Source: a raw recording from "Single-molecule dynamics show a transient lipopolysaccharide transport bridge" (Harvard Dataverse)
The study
The authors record single dye-labelled subunits of the lipopolysaccharide (LPS) transport machine (LptA, B, C, D or E) in bacteria, inferred to be live Escherichia coli. These proteins carry LPS from the inner to the outer membrane. Fast movies serve tracking; slower ones serve spot lifetimes.

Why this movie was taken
It is one of several control recordings, to compare with cells making extra LptC. The cells carry arabinose-inducible wild-type LptC, here without arabinose. Yellow to white: labelled LptC, the inner-membrane-anchored subunit (tag and dye unknown). Blue: cell bodies from one inverted phase-contrast still taken about 27 s earlier and repeated in every frame, so it cannot show change and may be offset. TIRF lights only the cell side next to the coverslip. 150 frames, 0.10 s apart, 0 to 15.2 s of a 51 s recording; no stimulus. The 30.7 µm square is a spot-rich crop, 0.080 µm per pixel, smoothed and background-subtracted, with fixed contrast (brightest objects saturate) and no bleach or drift correction. Brightness and spot counts are not comparable between movies. Spots can vanish by bleaching, blinking or leaving the lit zone; some may be dye on the glass.

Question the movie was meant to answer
How do single labelled LptC molecules behave over time in cells without induced extra LptC?

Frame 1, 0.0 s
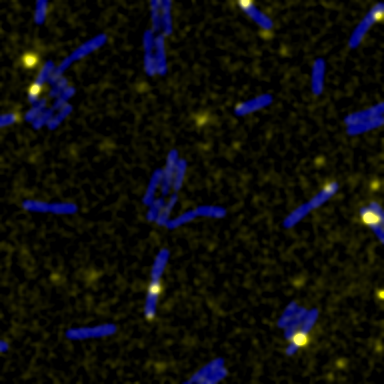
These rods, probably *E. coli*, must keep moving LPS from the inner membrane, where it is finished, to the outer membrane. In work on purified and cellular Lpt proteins, the ATPase LptB2 powers LptFG to extract LPS, LptC's periplasmic domain receives it, and LptA carries it across the periplasm to the LptD-LptE gate. LptC crosses the inner membrane with one helix, which in the assembled transporter sits between LptF and LptG (PMC9972910). LptC outside a bridge, whether alone or within LptB2FG, should therefore diffuse in that membrane, while LptC joined through LptA to LptD should stay put if LptD is as immobile as other outer-membrane proteins such as OmpA (PMC3637615). The recording can test this by asking whether each labelled LptC wanders or holds its place, and for how long, when no extra LptC is induced.

At this first instant only a few molecules are detectable: most cells carry no clear spot, while one long rod has a bright spot near its middle and a fainter one at its pole, and another has a dim one near one end. Sparse labelling or prior bleaching could explain this, so it does not count Lpt machines. The saturated objects on the clustered cells may be several dyes or debris, and comparable spots lying off any cell are probably dye on the glass. One frame cannot yet separate bridged from mobile LptC.

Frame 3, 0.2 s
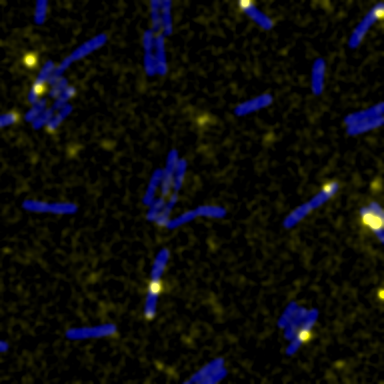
Three labelled LptC molecules, or small groups of them, shift along their cells within 0.2 s, which suggests they are not held in a finished bridge. The spots on the left-hand and lower-right cell clusters move roughly 0.3 and 0.4-0.5 µm, and the one near the middle of the long rod moves about 0.25 µm in the second 0.1 s. Bright spots off the cells stay fixed, so stage drift is not the cause. Lateral diffusion in the inner membrane, of LptC alone or of LptC carried in LptB2FG, would produce steps of this size. The lower-right spot also dims early, so loss of an overlapping dye could explain part of its shift, but it keeps moving afterwards. This makes stationary debris less likely for these objects.

By contrast, LptC at the pole of the long rod and near the end of the oblique right-hand rod stays within about 0.1 µm, as expected if it is tethered through LptA, although two steps cannot exclude slow or confined diffusion. The saturated object at the right-hand cells resolves into two adjoining spots, so it probably contains more than one dye.

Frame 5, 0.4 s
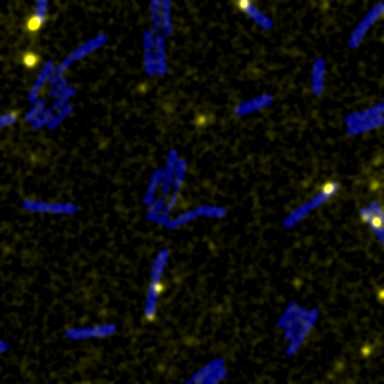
Several LptC signals end abruptly, most simply because single dyes bleach or blink, so disappearance alone does not show that LptC has left a bridge. On the lower-right cluster the moving spot is gone by 0.3 s; on the left-hand cluster it dims and is gone by 0.4 s, as is a spot at the pole of the upper-right cell. One of the two adjoining spots at the right-hand cells also falls to a faint remnant, which supports more than one dye there. Conversely, a spot appears near the upper left at 0.3 s and brightens in place. It lies about 0.3 µm beyond a cell's outlined tip, so it may be LptC if the outline is offset, or dye on the glass.

The mid-rod LptC keeps moving, shifting another 0.25 µm sideways while dimming, as a diffusing molecule would, or as an overlapping dye went dark. LptC at that rod's pole and near the end of the oblique right-hand rod holds its place within about 0.15 µm, so these remain the better candidates for bridged molecules.

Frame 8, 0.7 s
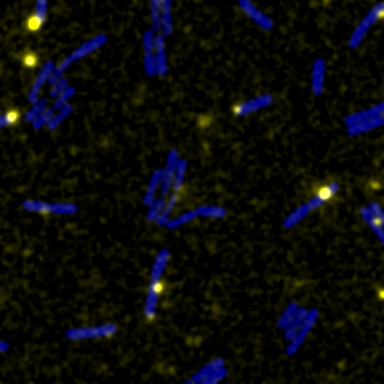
The oblique right-hand rod now weakens the bridged reading I gave its LptC. After holding within about 0.1 µm to 0.5 s, the signal shifts inward along the cell in successive frames, about 0.5 µm in all, while brightening. A molecule moving in the inner membrane would do this, but the brightening suggests it also came closer to the coverslip or that a second labelled LptC joined the spot, which could shift its centre. A short hold followed by movement is what release from a brief bridge would look like, though a pause in diffusion would too.

The mid-rod LptC holds its new position within about 0.1 µm, and its polar neighbour stays too, so both remain compatible with tethering through LptA or with confinement. Three tenths of a second cannot separate these.

The signal at the left-edge rod's pole, faint until now, brightens sharply at 0.5 s and stays put, and another rises at the short central rod's pole. Signal also returns to the upper-right pole that had gone dark, consistent with dye blinking or another LptC arriving. Meanwhile the bright top-centre polar spot fades by 0.6 s without moving far, favouring bleaching, blinking or exit from the lit zone.

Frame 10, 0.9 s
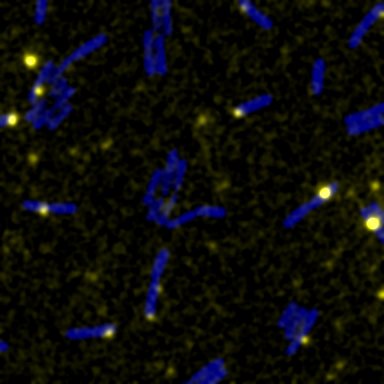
LptC on the oblique right-hand rod has stopped shifting and holds its place within about 0.1 µm. An earlier move followed by a pause could mean a diffusing molecule was captured by a bridge, but 0.2 s is short, and a second dye lighting up could have produced the earlier shift.

The mid-rod LptC barely moves between 0.7 and 0.8 s, then falls to a faint remnant within one frame. A drop without wandering favours bleaching or blinking, so its bound time may be cut short by the dye. The top-left spot beyond the cell tip likewise dims in place, then vanishes. LptC at the long rod's pole persists, still the steadiest candidate for tethering.

At the right-hand cells, the signal brightens sharply as its centre shifts about 0.4 µm in two even steps. It moves to a place that neither of the earlier adjoining spots occupied, so a diffusing LptC that also comes nearer the coverslip fits better than a dark dye recovering at an old site. Other LptC signals emerge gradually on the left-hand and lower-right clusters and the two horizontal rods, through dye recovery or entry into the lit zone.

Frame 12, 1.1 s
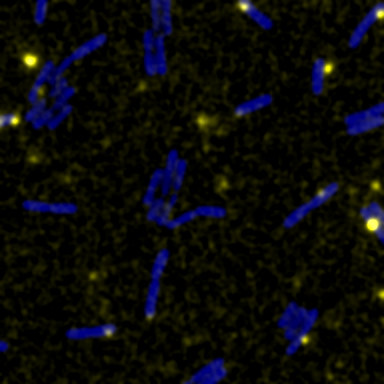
LptC on the oblique right-hand rod was not settled after all. It shifts about 0.2 µm inward along the cell by 1.0 s while still bright, then collapses to a faint remnant within one frame. This weakens my suggestion that a bridge had captured it. The single-frame loss fits a dye bleaching or blinking, and the remnant suggests either a second label or incomplete emission in that exposure.

Other LptC signals also look short-lived. Those on the left horizontal rod and the short central rod's pole disappear by 1.0 s, and the mid-rod remnant is gone. At the top-centre pole, however, the signal returns brightly, so permanent bleaching is now less likely unless a different LptC arrived; blinking or re-entry into the lit zone would also fit.

A bright spot appears at 1.1 s just outside the short upright rod, perhaps LptC if the outline is offset, or dye on the glass. The long rod's polar LptC stays put but dims, still compatible with tethering.

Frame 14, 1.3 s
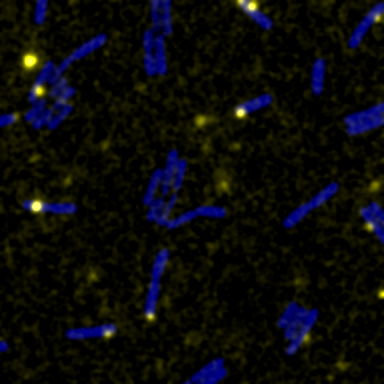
Labelled LptC again behaves in two ways: some signals hold their place while others shift along the cell. The long rod's polar LptC recovers brightness at its old position, so its earlier dimming was not permanent bleaching. This still fits tethering through LptA, though confinement by the curved pole could look the same. LptC on the lower horizontal rod also stays within about 0.1 µm.

At the upper-right pole, LptC shifts roughly 0.4 µm inward while dimming, as expected for unbridged LptC diffusing. The top-centre rod now shows two signals about 1 µm apart, one still polar and one further inward, so at least two labels are probably present, and the apparent inward step need not be one molecule moving.

Signal rises over two frames at the short central rod's pole, on the left horizontal rod and in the left-hand cluster, with little displacement, through dye recovery or arrival near the coverslip. The right-hand signal keeps moving along its cell, about 0.3 µm since 1.0 s, while its brightness falls in steps. Mobile LptC passing out of the well-lit zone fits, though loss of one of several dyes could also dim it. The oblique rod's remnant is gone.

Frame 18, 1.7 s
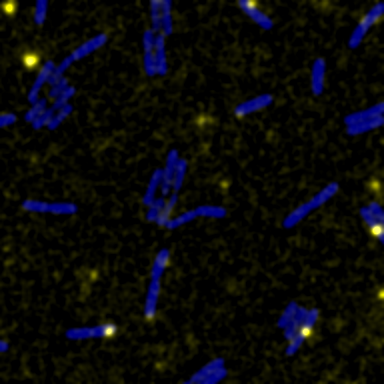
Some labelled LptC switches in brightness while staying nearly in place, so tethering or confinement and dye blinking are hard to tell apart there. LptC near the lower horizontal rod's end stays within about 0.2 µm and brightens. Another signal holds near the long rod's opposite end from 1.4 to 1.6 s, then fades. The long rod's original polar LptC also dims in place but persists, still compatible with tethering through LptA.

On the lower-right cluster, the signal shifts about 0.3 µm by 1.4 s, then brightens sharply with little further movement. Capture by a bridge is possible, but dye recovery or a second label fits too. At the right-hand cells, brightness rises, falls and rises again while the centre keeps advancing the same way along the cell, usually by less than 0.3 µm a frame. One mobile LptC with changing brightness explains that steady progress more simply than several fixed labels taking turns.

The upper-right rod shows polar and inner signals together at 1.6 s, then loses most of the polar one, so at least two labels are present. LptC on the left horizontal rod and left-hand cluster disappears without wandering. A bright spot switches on away from any visible cell, so abrupt appearance does not itself show membrane arrival.

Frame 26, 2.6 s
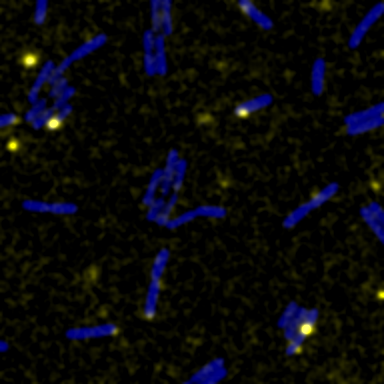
The LptC at the middle of the long rod moves rather than holding. It emerges at 1.8 s, is bright from 2.0 to 2.2 s and is almost gone by 2.3 s, and in that brief visit its position shifts by up to about 0.4 µm, too much for a bridge to an immobile LptD. Confined or slow diffusion fits better, with loss through the dye or exit from the lit zone. Mid-rod signal had faded earlier, so either its dye recovered or another LptC arrived. The polar LptC flickers but keeps its place, by far the stiller of the two.

LptC on the lower horizontal rod also moves: it steps about 0.35 µm and back between 1.8 and 2.0 s, then elongates and lies roughly 0.45 µm farther poleward by 2.3 s before leaving a faint polar remnant. One molecule moving during an exposure fits, though one of two labels may have darkened. At the short central rod's pole, LptC shifts back and forth by up to about 0.5 µm. The left-hand cluster's LptC shifts roughly 0.4 µm before brightening, again suggesting mobility. On the lower-right cluster LptC dims and recovers within about 0.3 µm, favouring dye switching. Off-cell spots also switch abruptly.

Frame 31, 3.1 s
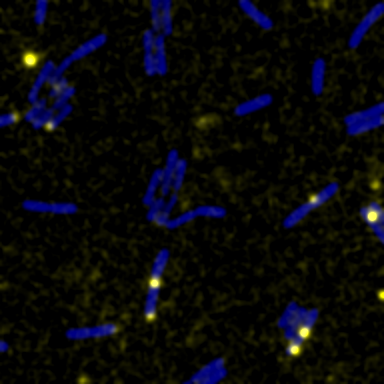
Labelled LptC signals again at the middle of the long rod, now at the narrow waist visible there in the phase image, about 0.5 µm from where the last mid-rod signal faded. It flickers weakly at 2.6-2.8 s, is undetectable at 2.9 s, then is bright and within about 0.1 µm at 3.0-3.1 s. Its polar neighbour persists and brightens. Repeated emission at the waist within half a second could be one held LptC with a blinking dye, perhaps bridged through LptA, but the new site means it need not be the earlier molecule. Dark gaps would shorten apparent bound times.

Other LptC seems to hold and then shift. On the left-hand cluster the signal stays within about 0.2 µm to 2.9 s, then moves roughly 0.5 µm by 3.1 s while dimming. That could be release from a bridge, or loss of one of two overlapping dyes. At the short central rod's pole, LptC shifts about 0.5 µm and is gone by 3.0 s, perhaps diffusing out of the lit zone. On the lower-right cluster a second LptC brightens nearer the tip while the first still shines. An off-cell dye also vanishes by 2.8 s, so loss alone is not release.

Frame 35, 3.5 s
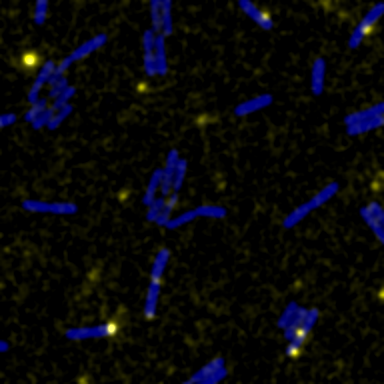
Labelled LptC at the waist of the long rod again loses most of its signal in one frame, at 3.2 s, leaving a weak remnant that flickers within about 0.3 µm to 3.5 s. Emission keeps returning near this narrow site, so a held LptC with a blinking dye, perhaps bridged through LptA, remains possible. But the remnant is too dim and its position too scattered to show a hold, and several labels could visit the waist. Its polar neighbour dims without wandering.

On the lower horizontal rod, the faint polar LptC brightens strongly by 3.3 s, then its centre shifts roughly 0.2-0.3 µm inward by 3.4 s and stays bright. Slow or polar-confined diffusion fits, but a second dye lighting up could move the centre similarly.

The left-hand cluster's LptC brightens, holds within about 0.2 µm and vanishes by 3.5 s. The right-hand signal dims over several frames while drifting about 0.4 µm toward the cell end, then disappears, as mobile LptC leaving the lit zone might, though several labels could fade in turn. On the upper-right rod, LptC appears at 3.3 s, is undetectable at 3.4 s, then returns within about 0.2 µm: another dark gap that would split one dwell into two.

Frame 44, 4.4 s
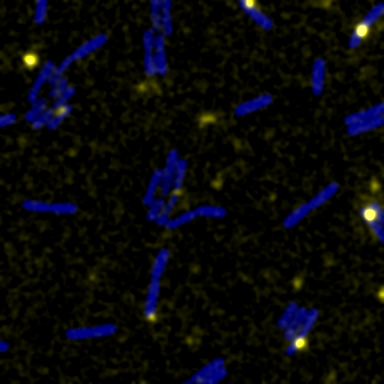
Labelled LptC on the top-centre rod seems to leap, but two emitters explain it better than one molecule. The signal first drifts about 0.4 µm away from its pole by 3.9 s, as a mobile membrane protein would. At 4.1 s signal lies about 1.25 µm away, near the rod's other end, and holds there. On-cell LptC in this movie usually moves 0.1-0.3 µm in 0.1 s, and a faint second signal already shows near that other end at 3.7 s while the first still shines. One label darkening as another lights up therefore fits best.

The lower-right cluster supports the same caution: two LptC signals alternate in brightness, both fade by 4.1 s, and one returns strongly between their sites, about 0.5 µm inward from the tip-side one, so dye switching and movement may combine. On the upper-right rod, LptC goes dark by 3.7 s and returns bright about 0.4 µm away, through movement in the dark or a different molecule.

The long rod's mid-cell LptC and the lower horizontal rod's polar signal vanish by 3.7 s. The long rod's polar LptC persists, brightening in place, and remains the best candidate for tethering.

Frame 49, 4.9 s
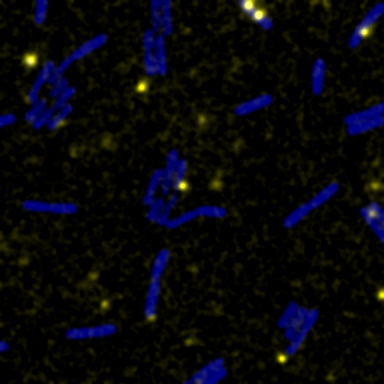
LptC on the left-hand cluster keeps wandering, as expected for unbridged LptC diffusing in the inner membrane. It moves about 0.65 µm by 4.5 s, then 0.2-0.3 µm per frame, dimming at 4.6 s and brightening at 4.7-4.8 s before dropping to a faint remnant. Approach to the coverslip or slower motion within an exposure could explain the brightening, though a second label cannot be excluded.

On the top-centre rod, a second LptC lights up from 4.7 s near mid-cell, within about 0.1 µm of where signal was lost at 4.0 s, while the one near the rod's end stays bright about 1 µm away. This supports two labels, one of which had gone dark, rather than the earlier apparent leap. The lower-right cluster makes a similar point: a spot appears about 1 µm beyond its tip at 4.7 s while the original still shines, then the original fades. This newcomer is off the outlined cell and may be dye on the glass.

The right-hand signal dims nearly in place, favouring dye loss over release. The long rod's polar LptC weakens but persists there, still compatible with tethering through LptA.

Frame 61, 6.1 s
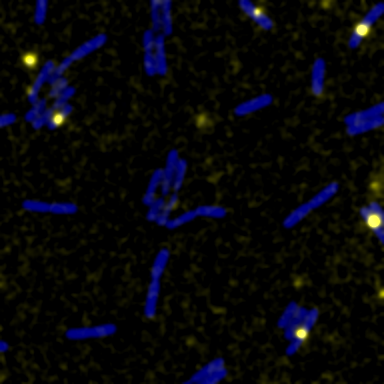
The two LptC signals on the top-centre rod draw together, giving better evidence for movement in the inner membrane than an abrupt leap. Their separation stays near 1.0-1.1 µm to 5.2 s, falls to about 0.7 µm by 5.4 s, and at 5.5 s a single elongated signal lies between them. Both had shifted along the rod, so at least one and probably both diffuse. Simple switching between two fixed dyes would not readily give this progression. The merged signal then dims, probably as a dye darkens. This meeting is not evidence that the molecules bind each other.

LptC on the upper-right rod moves, then holds within about 0.05 µm from 5.5 to 5.9 s, as still as a dye on glass, and then shifts roughly 0.4 µm while bright. A diffusing LptC taking its usual 0.1-0.2 µm steps would seldom stand that still for five frames, so a brief bridge is a good candidate, though local trapping could look alike. The long rod's polar LptC, my best tethering candidate, fades without wandering, so the dye may have ended first.

The right-hand signal moves about 0.3 µm along its cell, is undetectable at 5.5 s, reappears about 0.7 µm farther on and then works back, as one mobile LptC with a one-frame blink would. The lower-right cluster's LptC brightens within about 0.3 µm after flickering faintly.

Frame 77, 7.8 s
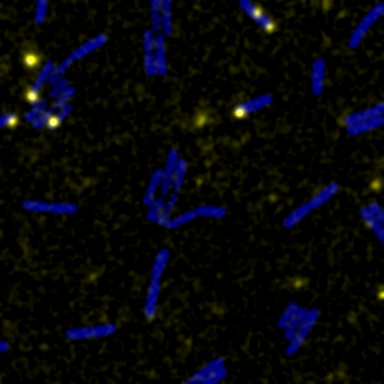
An LptC signal near the middle of the top-centre rod is now the best tethering candidate. It stays within about 0.05 µm from 6.1 to 7.8 s, as still as dye on the glass, where unbridged LptC would probably wander farther. It settled where two mobile signals had met, so capture of one into a bridge is possible, but an immobile dye left shining there is not excluded. A second LptC near the rod's pole brightens by 6.4 s and shifts 0.1-0.2 µm between many frames, is undetectable from 7.3 to 7.5 s, then returns within about 0.3 µm, which suggests dye blinking.

LptC in the right-hand cells shifts about 0.7 µm along them between 6.4 and 6.9 s, in small successive steps and still bright until the end, then is gone by 7.2 s. That steady travel favours one diffusing LptC over labels fading in turn. On the lower-right cluster, LptC collapses to a remnant nearer the tip before vanishing.

The long rod's polar LptC was not finally lost: faint signal returns at its old site, and signal flashes at the rod's waist at 6.4 s. At the left-edge pole, LptC appears and moves about 0.7 µm toward the tip by 7.8 s, so it is mobile; the signal at the short central rod's pole could be dye recovery or arrival in the lit zone.

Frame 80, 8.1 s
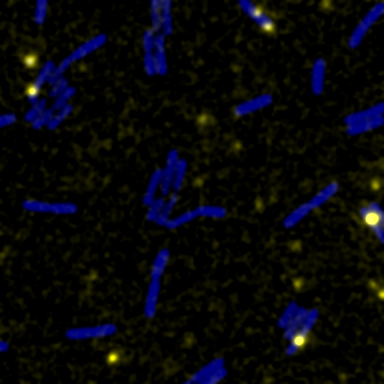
The inner LptC on the top-centre rod still holds its place, within about 0.05 µm, so it has now kept its position for about 2 s. This modestly strengthens the case for tethering through LptA, though confinement or an immobile dye remains possible. Its polar neighbour also persists but shifts 0.1-0.3 µm from frame to frame, so the two molecules on one rod differ clearly in mobility.

LptC on the left-hand cluster shifts about 0.4 µm inward along its cell while staying bright, as slow diffusion of unbridged LptC might do. A second LptC at that cluster's lower edge and another at the short central rod's pole fade nearly in place by 8.0 s, favouring bleaching or blinking over release.

Signal returns to the lower-right cluster at 7.9 s, shifts about 0.35 µm and brightens by 8.0 s, then nearly stops. Capture by a bridge is conceivable, but 0.1 s of holding cannot show it. The right-hand signal rises from a faint trace to saturation over two frames while its centre moves 0.2-0.3 µm per frame. A mobile LptC coming into the well-lit zone fits, though several dyes lighting up would also brighten it.

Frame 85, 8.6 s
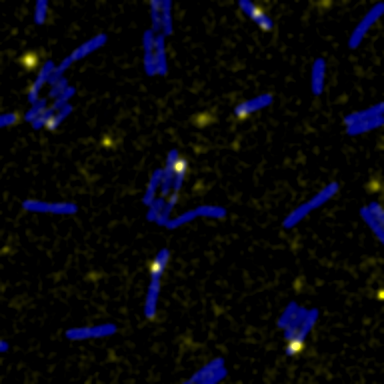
The inner LptC on the top-centre rod is still held, within about 0.05 µm in every frame, extending its stay to roughly 2.5 s. Unbridged LptC would probably have wandered, so tethering through LptA gains some support, though confinement or an immobile dye is not excluded. Its polar neighbour dims and shifts about 0.2 µm.

The lower-right cluster weakens the idea of capture: its LptC holds until 8.3 s, then shifts about 0.4-0.5 µm in all toward the tip by 8.6 s while staying bright. A short-lived bridge could release like this, but so could a pause in diffusion.

The right-hand signal, still saturated at 8.3 s, dims slightly and then vanishes in one frame. Several dyes would rarely darken together, so this favours one bright emitter or joint exit from the lit zone, in line with its travel as a single signal.

LptC on the left-hand cluster fades nearly in place, while signals brighten on the central cluster and the long rod below it. The latter travels about 0.8 µm inward from that rod's far end between 8.3 and 8.6 s, a clear case of LptC moving in the inner membrane.

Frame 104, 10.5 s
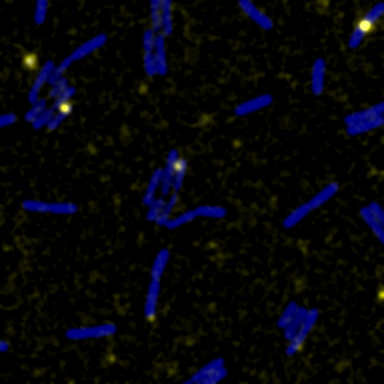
The inner LptC on the top-centre rod appears to finish its stay without wandering: it keeps within about 0.1 µm through 9.4 s, is only a faint trace nearby at 9.6 s and is gone by 10.2 s. It has held position for more than 3 s, which favours tethering through LptA. Fading in place suggests the dye ended first, so this stay is only a minimum bound time.

LptC at the short central rod's pole is less still. It stays within about 0.2 µm from 8.9 to 9.4 s, then shifts about 0.4 µm while bright by 9.6 s, so it was slowed or confined rather than firmly bridged. The central cluster's signal darkens and returns almost in place by 10.2 s, consistent with blinking.

On the upper-right rod, LptC gives the longest run so far. It appears near the pole by 9.1 s, lies about 0.6 µm inward at 9.6 s, is dark for one frame at 9.9 s, reappears about 0.45 µm farther on and reaches about 1.3 µm from its start by 10.2 s. Diffusion with a brief blink is the simplest reading. The lower-right signal shifts 0.1-0.3 µm per frame while flickering and stays near the tip to about 9.8 s, then moves roughly 0.7 µm inward by 10.0 s and fades, suggesting loosely confined mobility rather than a fixed bridge.

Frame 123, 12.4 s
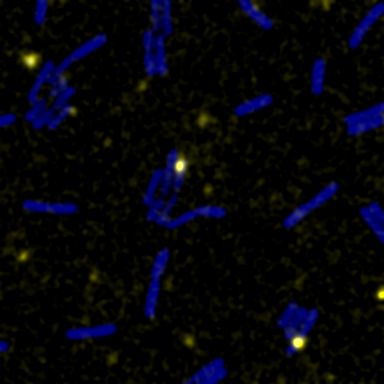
LptC on the upper-right rod now lingers after its apparent run inward. It stays bright from 10.5 to 11.8 s, shifting back and forth by up to about 0.5 µm without net travel, then dims and is gone by 12.4 s. A bridge anchored to an immobile LptD should hold more tightly, so slow or confined diffusion fits better than one stable bridge.

On the central cluster, LptC brightens at 10.8 s, is dark from 11.0 to 12.0 s, then returns within about 0.3 µm. That could be confined LptC with a blinking dye, though a replacement molecule could arrive there.

The lower-right cluster's LptC shifts 0.2-0.3 µm back and forth from 11.1 to 11.4 s, then about 0.4 µm toward the tip. A second emitter beside it, clear by 11.5 s and about 0.8 µm away, means the later inward jump of about 0.7 µm need not be one molecule: signal returns close to where that second emitter had shone. LptC on the left-hand cluster shifts roughly 0.6 µm while dimming, then flickers weakly, suggesting mobility plus dye switching.

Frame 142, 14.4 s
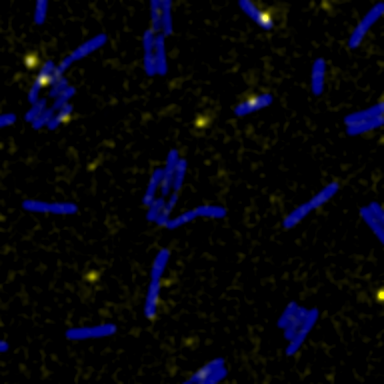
Labelled LptC on the central cluster now looks mobile, weakening my earlier suggestion that it kept one place while its dye blinked. While bright, it shifts about 0.3 µm one way by 12.6 s and about 0.8 µm back along the cell by 13.1 s, then nearly stops and is gone by 13.6 s. Diffusion with a pause fits, although overlapping labels could mimic the shifts. LptC at the left-hand cluster's lower edge also drifts about 0.2-0.3 µm between many frames, then shifts 0.5-0.6 µm while flickering, so confined diffusion is likely there too.

Another LptC on that cluster's upper rod is a tethering candidate: it emerges by 13.5 s and brightens within about 0.1 µm through 14.4 s. LptC near the top-centre rod's pole holds similarly from 13.6 s, at times as still as dye on the glass. At the short central rod's middle, signal vanishes at 14.1 s and returns within about 0.2 µm, consistent with blinking.

The lower-right cluster's LptC moves about 0.4 µm inward by 12.7 s, stays within roughly 0.2-0.3 µm to 13.4 s, then is dark, which does not show release.

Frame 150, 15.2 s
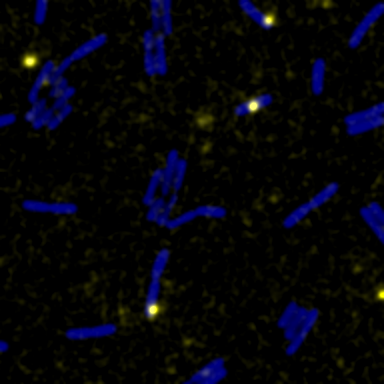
Labelled LptC looks more mobile here, weakening my suggestions that the upper-rod spot on the left-hand cluster and the top-centre polar spot were tethered. The first shifts about 0.45 µm along the cell by 14.7 s, stays within about 0.15 µm to 14.9 s, then moves back as it dims, until by 15.2 s only a faint signal lies at its starting place. There-and-back movement is what diffusion gives, although the last faint signal could be another label. The second holds within about 0.2 µm to 14.7 s, then shifts about 0.4 µm poleward while still bright. Off-cell spots stay fixed, so the stage did not drift. Release from a short-lived bridge, or a pause in diffusion, fits the second.

LptC at the left-hand cluster's lower edge moves about 0.9 µm along its cell while brightening, pauses for 0.1 s, then fades and is gone by 15.1 s, more like diffusion followed by dye loss.

On the short central rod, LptC nearly disappears, then brightens as it shifts about 0.3 µm toward the cell's midline, perhaps moving around the membrane toward the coverslip. Signal about 0.6 µm from one pole of the long rod flickers, then returns strongly within about 0.3 µm, so blinking still limits how long any hold can be followed.

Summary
LptC crosses the inner membrane with one helix, packed between LptF and LptG in the assembled transporter (PMC9972910). In other work, its periplasmic domain passes LPS from LptB2FG to LptA, which bridges to LptD-LptE in the outer membrane. Bridged LptC should stay put, while LptC outside a bridge, alone or in LptB2FG, should diffuse.

Mobile LptC dominated. On-cell signals moved a median of about 0.13 µm per 0.1 s frame, against about 0.04 µm for dye off the cells, and their spread kept growing over half a second. Clear runs occurred on the right-hand cells (0.7-1.9 and 6.4-6.9 s), the top-centre rod, where two signals drew together (5.2-5.5 s), the long rod (8.3-8.6 s, 0.8 µm) and the upper-right rod (9.1-10.2 s, 1.3 µm). Firm holds were few. An inner LptC on the top-centre rod stayed within about 0.1 µm from 6.0 to 9.4 s, then faded in place. The long rod's polar signal kept one site, dimming by half or more near 5 s but flickering there until about 14 s. Most unbroken appearances lasted only a few tenths of a second, and detectable on-cell signals fell from about eight to four per frame, as bleaching would produce. The population showed no directional trend.

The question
Partly answered. Without induced extra LptC, most labelled molecules that can be followed move, while a minority stand as still as dye on glass for 0.5 s to more than 3 s. The clearest hold is the inner top-centre signal; mobility is clearest in the runs listed above. Some holds ended in movement, so they were short or only pauses. A second uninduced recording gave the same typical step.

The movie gives no bound lifetime: dyes darken in place, so holds are minimum times, and overlapping labels can mimic steps. Bridging itself is not visible, an immobile dye could mimic the best holds, and no cells with extra LptC are shown here for comparison.

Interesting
1. LptC may alternate between holding and moving. Signals stood still and then moved while bright on the oblique rod (0-0.5 s), the upper-right rod (5.5-5.9 s, within 0.05 µm) and the top-centre rod's pole (13.6-14.7 s). Bridges might form and break quickly, or LptC might be trapped locally; the inner-membrane protein TonB is confined to about 0.27 µm (PMC5147803). Confidence is low to moderate. Test by tracking LptC alongside labelled LptD, and after LptA depletion.

2. LptC signals recur near poles, as on the long, top-centre and short central rods. Polar Lpt machines are possible, but curvature confines molecules and shortens their projected steps. On the long rod, one weak polar site persisted while a separate bright signal lay about 0.5 µm away at 15.2 s. Confidence is low. Test by mapping many cells against a freely diffusing single-helix protein.

3. LptC signals recur around the long rod's middle, where the phase image shows a narrow waist, perhaps a division site. Those at 2.6-3.5, 4.6 and 6.4 s lay within about 0.3 µm of the waist; those at 0-2.3 s lay 0.4-0.8 µm from it and moved. Envelope growth at division might concentrate Lpt machines. Confidence is low. Test with a division marker, and measure blinking in fixed cells.

